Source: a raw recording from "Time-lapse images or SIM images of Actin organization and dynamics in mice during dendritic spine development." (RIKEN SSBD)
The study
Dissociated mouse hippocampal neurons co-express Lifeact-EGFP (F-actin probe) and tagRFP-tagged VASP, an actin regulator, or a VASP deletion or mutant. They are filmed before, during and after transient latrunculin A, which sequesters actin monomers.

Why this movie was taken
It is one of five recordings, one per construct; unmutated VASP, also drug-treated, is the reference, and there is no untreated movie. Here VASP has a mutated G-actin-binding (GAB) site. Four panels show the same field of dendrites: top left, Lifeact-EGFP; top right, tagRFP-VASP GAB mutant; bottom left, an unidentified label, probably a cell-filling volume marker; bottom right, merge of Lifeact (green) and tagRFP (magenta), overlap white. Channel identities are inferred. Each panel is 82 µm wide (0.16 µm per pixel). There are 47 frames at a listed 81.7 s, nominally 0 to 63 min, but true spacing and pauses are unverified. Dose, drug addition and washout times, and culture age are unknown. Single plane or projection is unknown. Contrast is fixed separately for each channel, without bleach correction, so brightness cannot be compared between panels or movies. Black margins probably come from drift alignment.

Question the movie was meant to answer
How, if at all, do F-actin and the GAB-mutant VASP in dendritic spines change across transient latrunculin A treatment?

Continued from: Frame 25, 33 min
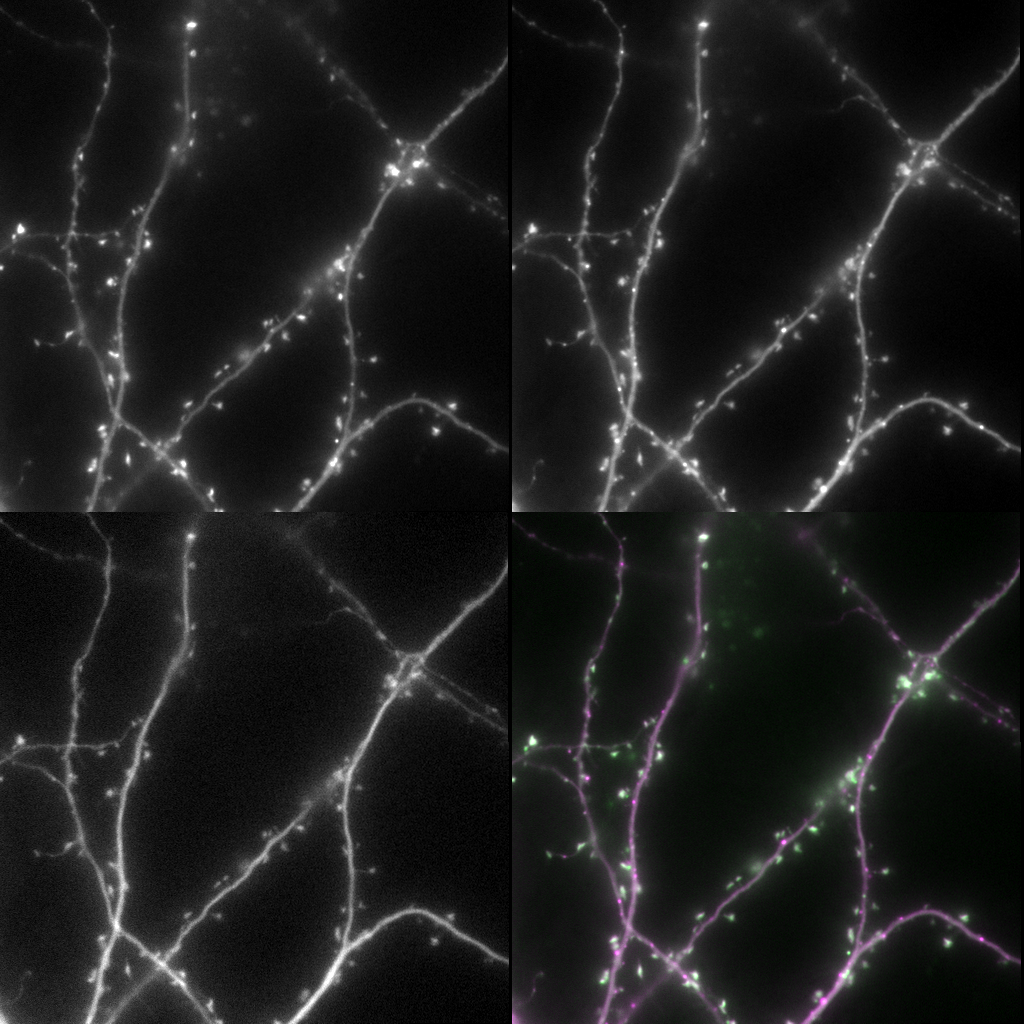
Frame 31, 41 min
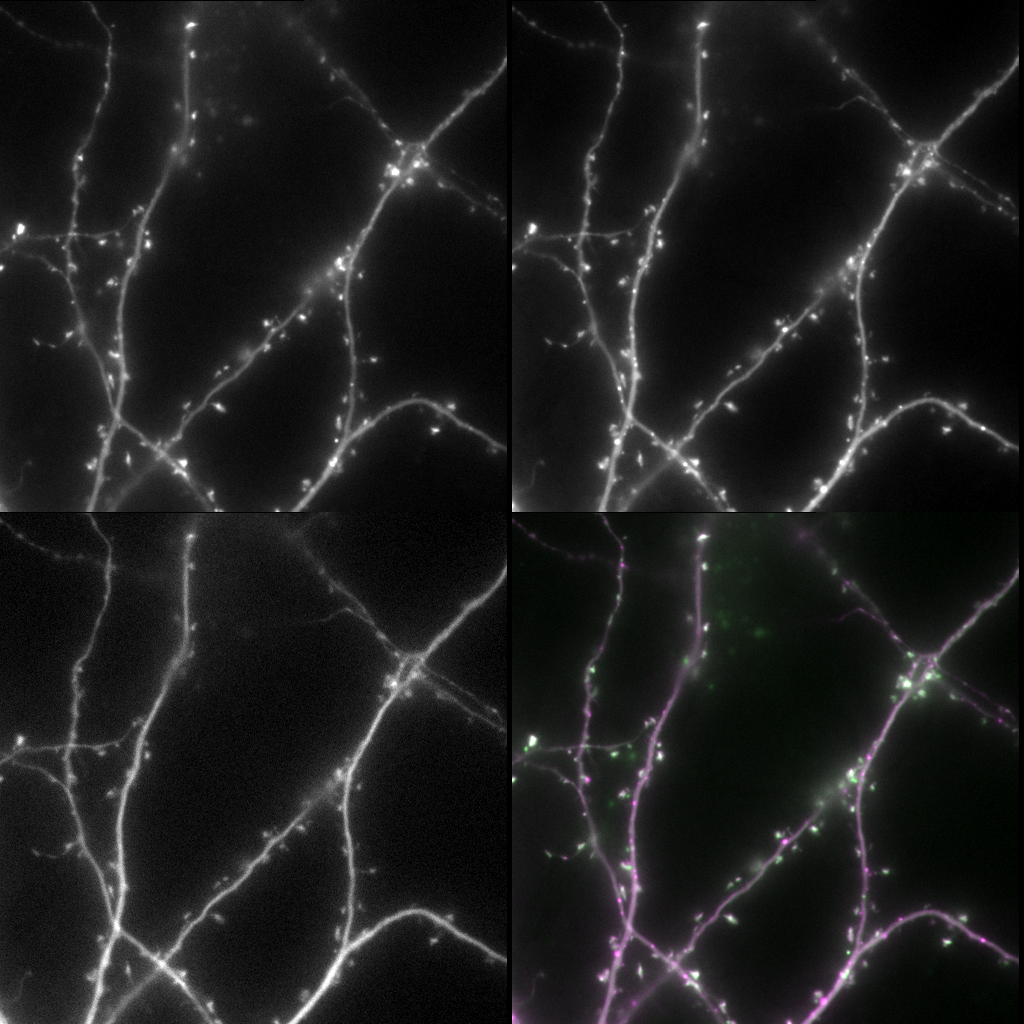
The spines keep their rebuilt F-actin from 33 to 41 min. Most heads stay strongly Lifeact-positive at the same sites, with no field-wide collapse or further surge. Because filaments in most spine heads turn over quickly, holding this level for so long requires continued polymerization, so endogenous VASP and other assembly factors probably suffice, with or without help from the mutant.

Local remodelling goes on. A spine beside the lower part of the central diagonal dendrite develops a brighter, elongated head and gains GAB mutant and volume marker too, so the mutant follows actin into a growing head, although its presence does not show that it drives the change. By contrast, an already elongated head near the junction with the curved dendrite keeps its shape without a clear gain. The narrow head beside the lower-left dendrite stays slender, so its earlier reshaping was not a brief flicker.

The mutant's bright shaft puncta hold their positions, again suggesting a pool anchored independently of head actin.

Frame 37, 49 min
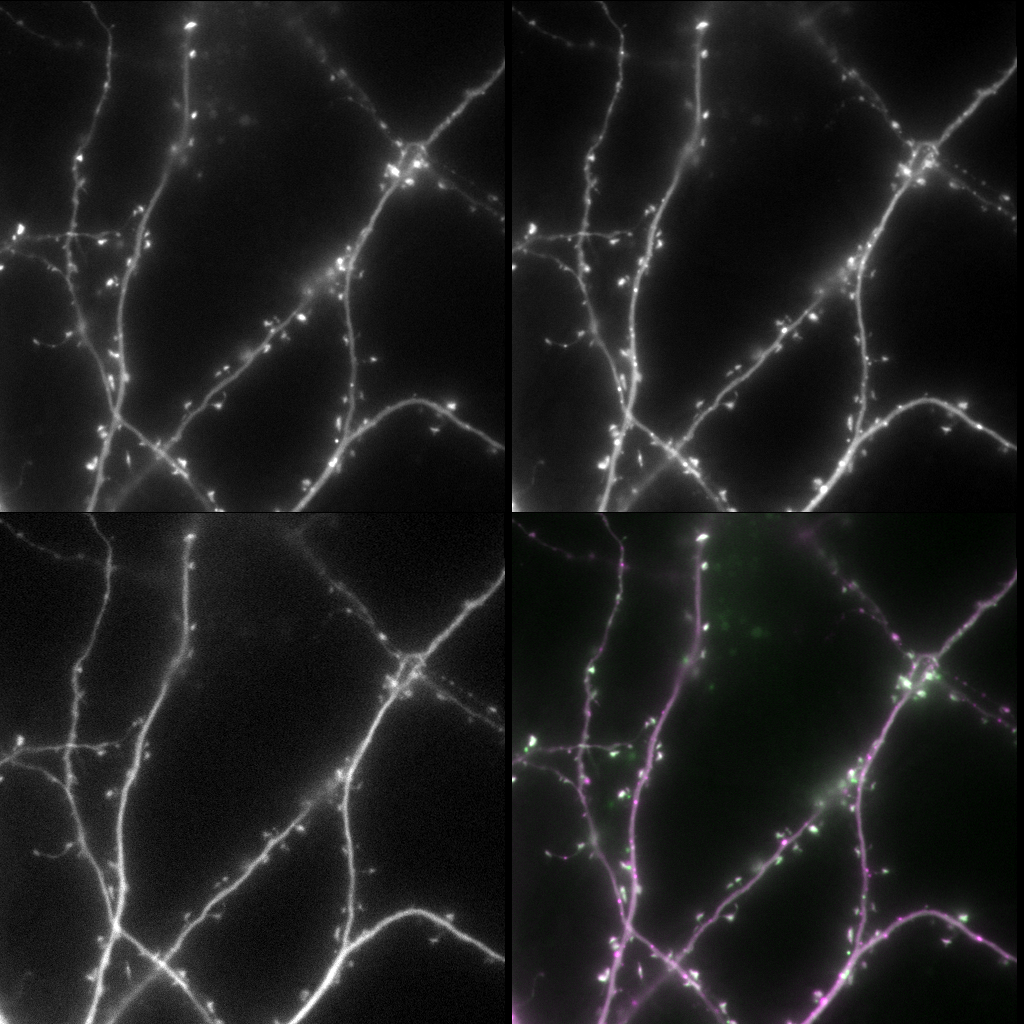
The spines keep their overall F-actin balance from 41 to 49 min, but individual heads change in opposite directions. The head that had elongated beside the lower central diagonal dendrite peaks at about 44 min, then loses about a third of its Lifeact and mutant by 49 min, with a fall in the volume marker too, so it is shrinking as part of its actin network disassembles. A compact, still bright head remains, and at 49 min it has put out a faint, hooked process from its tip, probably a brief filopodium-like extension. The outer spine below the curved dendrite loses about half of its Lifeact and becomes a thin, irregular shape, again with less mutant and volume marker. Meanwhile, a head beside the lower-left dendrite gains Lifeact and volume marker while the mutant hardly changes, so it enlarges without matching recruitment of the mutant. With many neighbours holding steady, this local turnover argues against renewed monomer shortage, although some heads could be tilting out of focus.

Thin processes near the dendrite crossing become more beaded in the GAB mutant and volume marker, so their cytoplasm is probably gathering into swellings. This could be an early stress response, but the thick dendrites remain smooth. Anchored mutant puncta persist.

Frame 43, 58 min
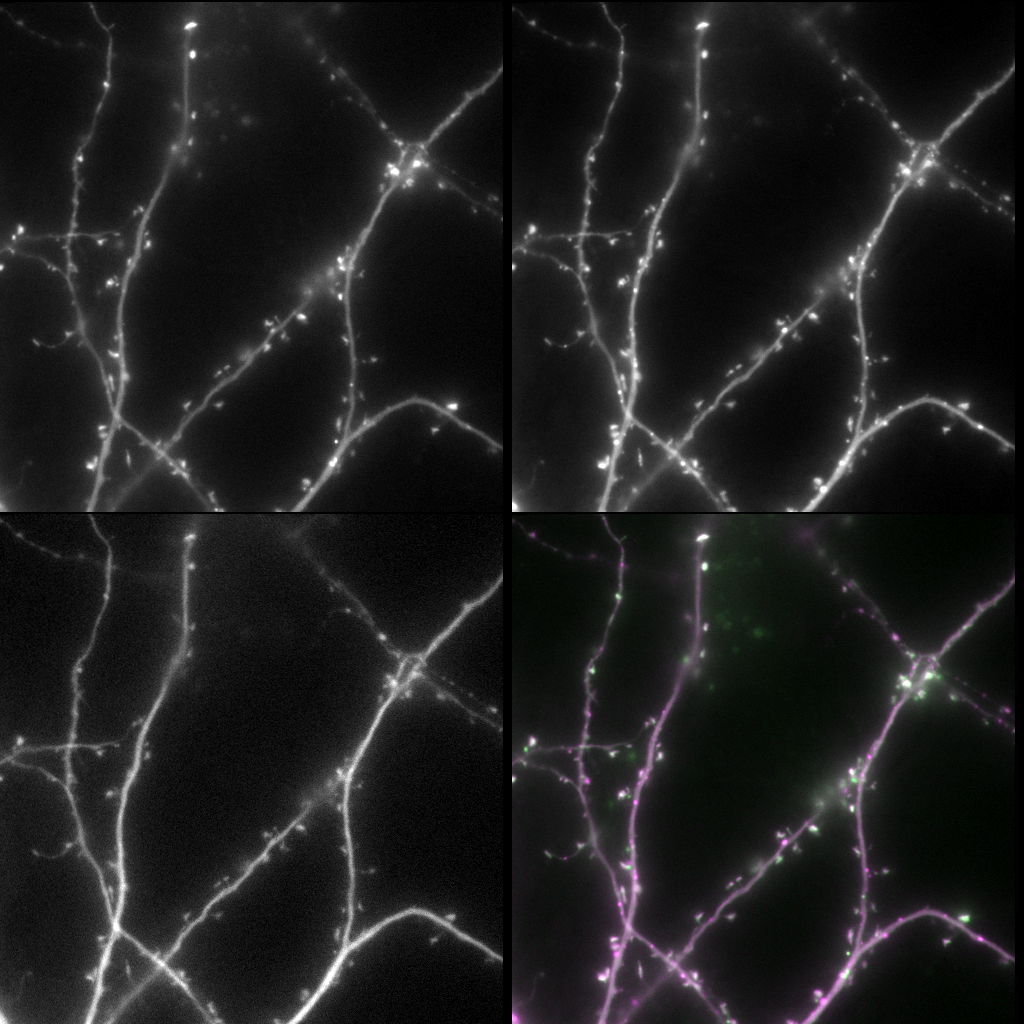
The spines keep most of their F-actin from 49 to 58 min while individual heads trade gains and losses against a slight field-wide decline, in which the median head loses about a tenth of each label relative to the shafts. On the curved dendrite, one outer head that was already bright enlarges a little further. Lifeact and the GAB mutant both rise by about 15% relative to the shafts and the volume marker by somewhat less, so the head probably gains size as well as filaments, with no sign that the mutant lags behind the actin. In contrast, a large head on the thin branch at the left edge shrinks and loses Lifeact. Opposite changes in the same bath again fit local control of assembly rather than altered drug exposure, although some tilt out of focus is possible.

Beside the lower central diagonal dendrite, the hooked process disappears from the spine head by about 50 min, so it was a short-lived extension. The head itself keeps losing Lifeact, mutant and volume marker and shrinks to a small, compact form. Its growth earlier in the recovery has therefore reversed, but the spine is not eliminated.

The thin processes stay beaded without affecting the thick dendrites, so any stress remains local. The mutant's shaft puncta stay anchored.

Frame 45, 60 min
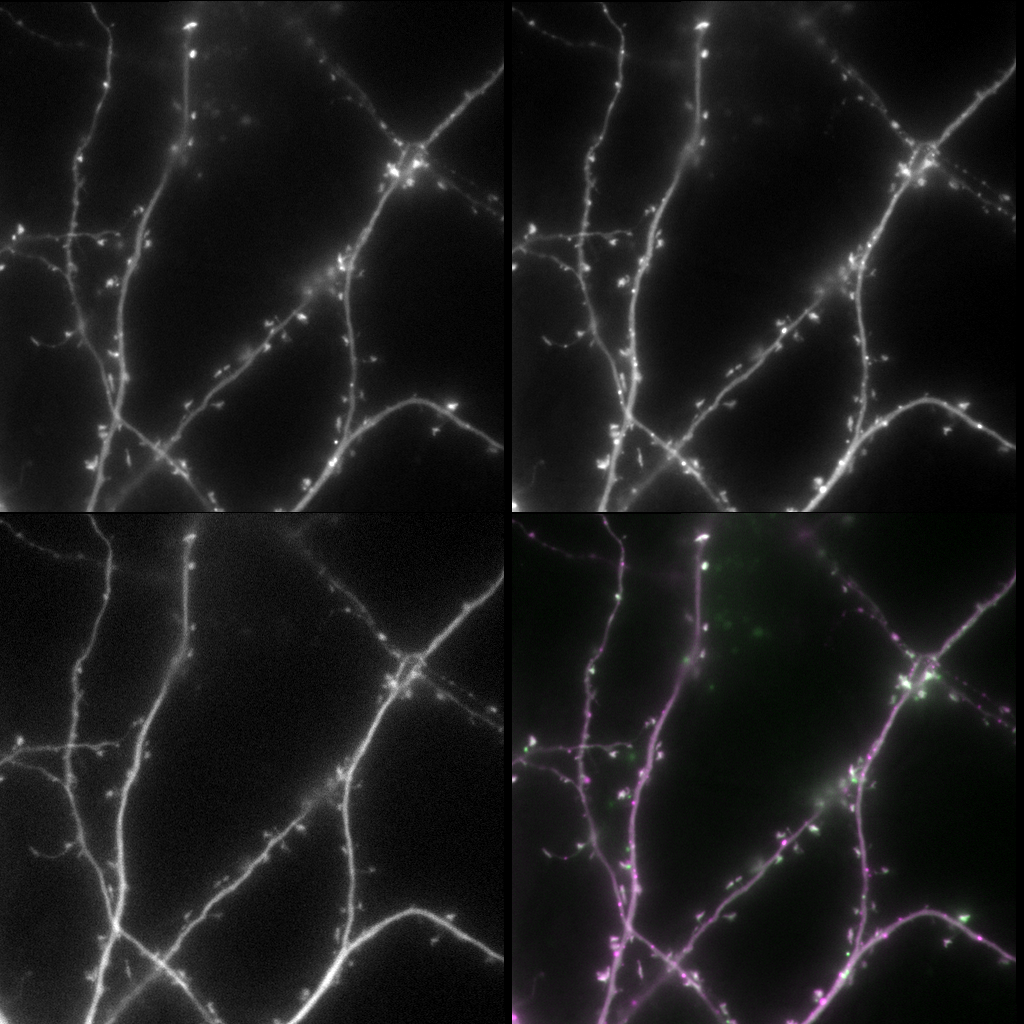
The spines hold their rebuilt F-actin balance from 58 to 60 min. All three labels dim by about a tenth in heads and shafts alike, so head-to-shaft ratios are unchanged and the dimming points to focus or illumination, not to actin loss. Most heads stay strongly Lifeact-positive at the same sites. Such stability over under three minutes says little about bulk drift, but because spine filaments elsewhere mostly turn over within about a minute, these heads have probably replaced much of their actin while keeping its amount nearly constant.

The outer head on the curved dendrite keeps its recent Lifeact gain relative to the shafts, though its outline becomes less compact and more irregular by 60 min. Its actin network is probably still being reshaped at the membrane, although a slight tilt could contribute.

The GAB mutant remains in the heads and in its fixed shaft puncta, so neither pool visibly drains into the other. The thin processes near the crossing stay beaded and the thick dendrites smooth, so any local stress has not spread.

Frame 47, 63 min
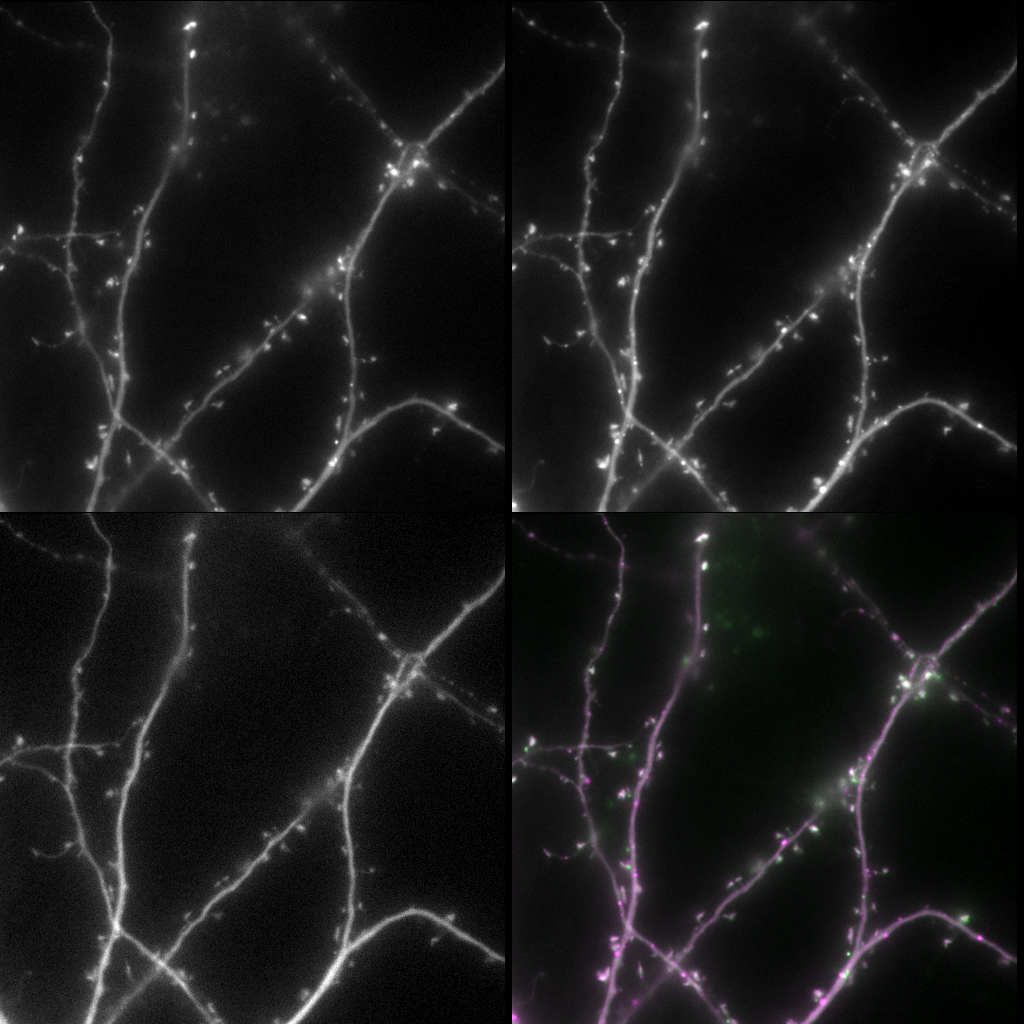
The spines end the recording in much the same rebuilt F-actin balance. From 60 to 63 min all three labels dim by a further 5 to 10% in heads and shafts together, so this again looks like focus or illumination rather than actin loss. Most heads stay Lifeact-positive at their sites, so monomer supply still seems sufficient. The outer head on the curved dendrite changes more: it stays bright at 62 min, then by 63 min is less compact and down by about a quarter in Lifeact and the GAB mutant relative to the shafts. The volume marker falls there too, so the head is probably shrinking or tilting out of focus rather than losing actin alone.

The GAB mutant stays in both the heads and most of its shaft puncta. Across the movie, its head signal fell little more than head volume when F-actin was lost and returned slightly ahead of the actin, while most puncta outlasted the loss. G-actin binding through the GAB site is therefore probably dispensable for returning to spines. In the unmutated VASP recording the order is the same, with VASP returning first, so the mutation does not abolish recruitment or recovery. Whether it slows or weakens recovery cannot be settled from one recording of each with uncertain timing, especially if endogenous VASP remains.

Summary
Dendritic spines hold their shape with F-actin, most of which turns over within about a minute, beside a slower pool [PMC4122166], and which therefore needs a constant monomer supply. At 0 min Lifeact is concentrated in spine heads, while the VASP GAB mutant fills shafts, forms puncta and reaches the heads less strongly. By 4–5 min heads lose Lifeact abruptly until it is hardly more concentrated there than the probable volume marker, probably because latrunculin A sequesters monomers. The heads also shrink by roughly a third in the volume marker. The depleted state lasts to about 21 min, with many small, irregular protrusions remaining, so membrane and adhesions apparently outlast most of the actin.

At 21–23 min heads on separate dendrites refill almost together, probably after washout. The mutant rises slightly before the bulk of the F-actin, and head volume follows by 29 min. The rebuilt actin then persists to 63 min while individual heads enlarge, shrink or change shape. Most of the mutant's bright puncta stay in place. Slow brightness swings shared by all three labels, including a dip at 16–26 min and a decline from about 57 min, reflect focus or illumination and not actin.

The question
Spine F-actin falls sharply by 4–5 min, stays low at 16 min and returns by 23–29 min. The GAB mutant's head signal falls little more than head volume does, leaves small foci on protrusions, and re-accumulates with, and slightly ahead of, the actin. G-actin binding by the mutant is therefore probably not needed for its return to heads, although it could form mixed tetramers with endogenous Ena/VASP proteins, which VASP joins without apparent bias [PMC4721544].

The recording of unmutated VASP shows the same sequence: collapse by 4–5 min, loss of VASP's head enrichment, then VASP returning before Lifeact, whose median head level regains about 90% of its start. Before the drug, unmutated VASP is more head-enriched relative to volume than the mutant.

The movie answers the descriptive question well, best at 0, 16, 22, 29 and 49 min. It answers the mechanism only partly: drug times are inferred from the response, true frame spacing is uncertain, and there is one recording per construct. A drop in the construct's shaft signal at 14–16 min occurs in all five recordings and is not specific to this mutant.

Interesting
1. The mutant leads the actin back into heads. At 22 min its excess over the volume marker is the highest of the movie, while Lifeact has made about a third of its rise. Unmutated VASP leads more clearly; in single recordings, the GAB mutant without its tetramerisation region and VASP without EVH2 show no clear lead. Recruitment may therefore start on barbed ends or EVH1 partners and need avidity. Confidence is moderate. Test with faster imaging in cells lacking endogenous Ena/VASP.

2. Recovery overshoots only in some heads. Among 82 heads lying off the shafts, the median Lifeact level is back to its pre-drug value at 29 min, but 40% exceed theirs by more than a fifth and 12% stay below half. Confidence is moderate, since focus and head volume also matter. Test with head-to-shaft ratios normalised to volume, a vehicle washout control, and phalloidin.

3. Two large, Lifeact-rich structures, beside the dendrite above the curved-dendrite junction and on the upper dendrite beyond the crossing, do not regain their original form. They may be actin-dependent heads lacking stable anchors, or another cell's processes. Confidence is high for the loss, low for the cause. Test with z-stacks, sparse labelling and synaptic markers.

4. Lifeact foci outlast the drug, and about two thirds of the mutant's puncta lie apart from them. They could mark slow-turnover filaments, while the puncta could be EVH1-anchored; either could be aggregates. Confidence in persistence is high, in identity low. Test with FRAP, phalloidin and an EVH1-mutant VASP.

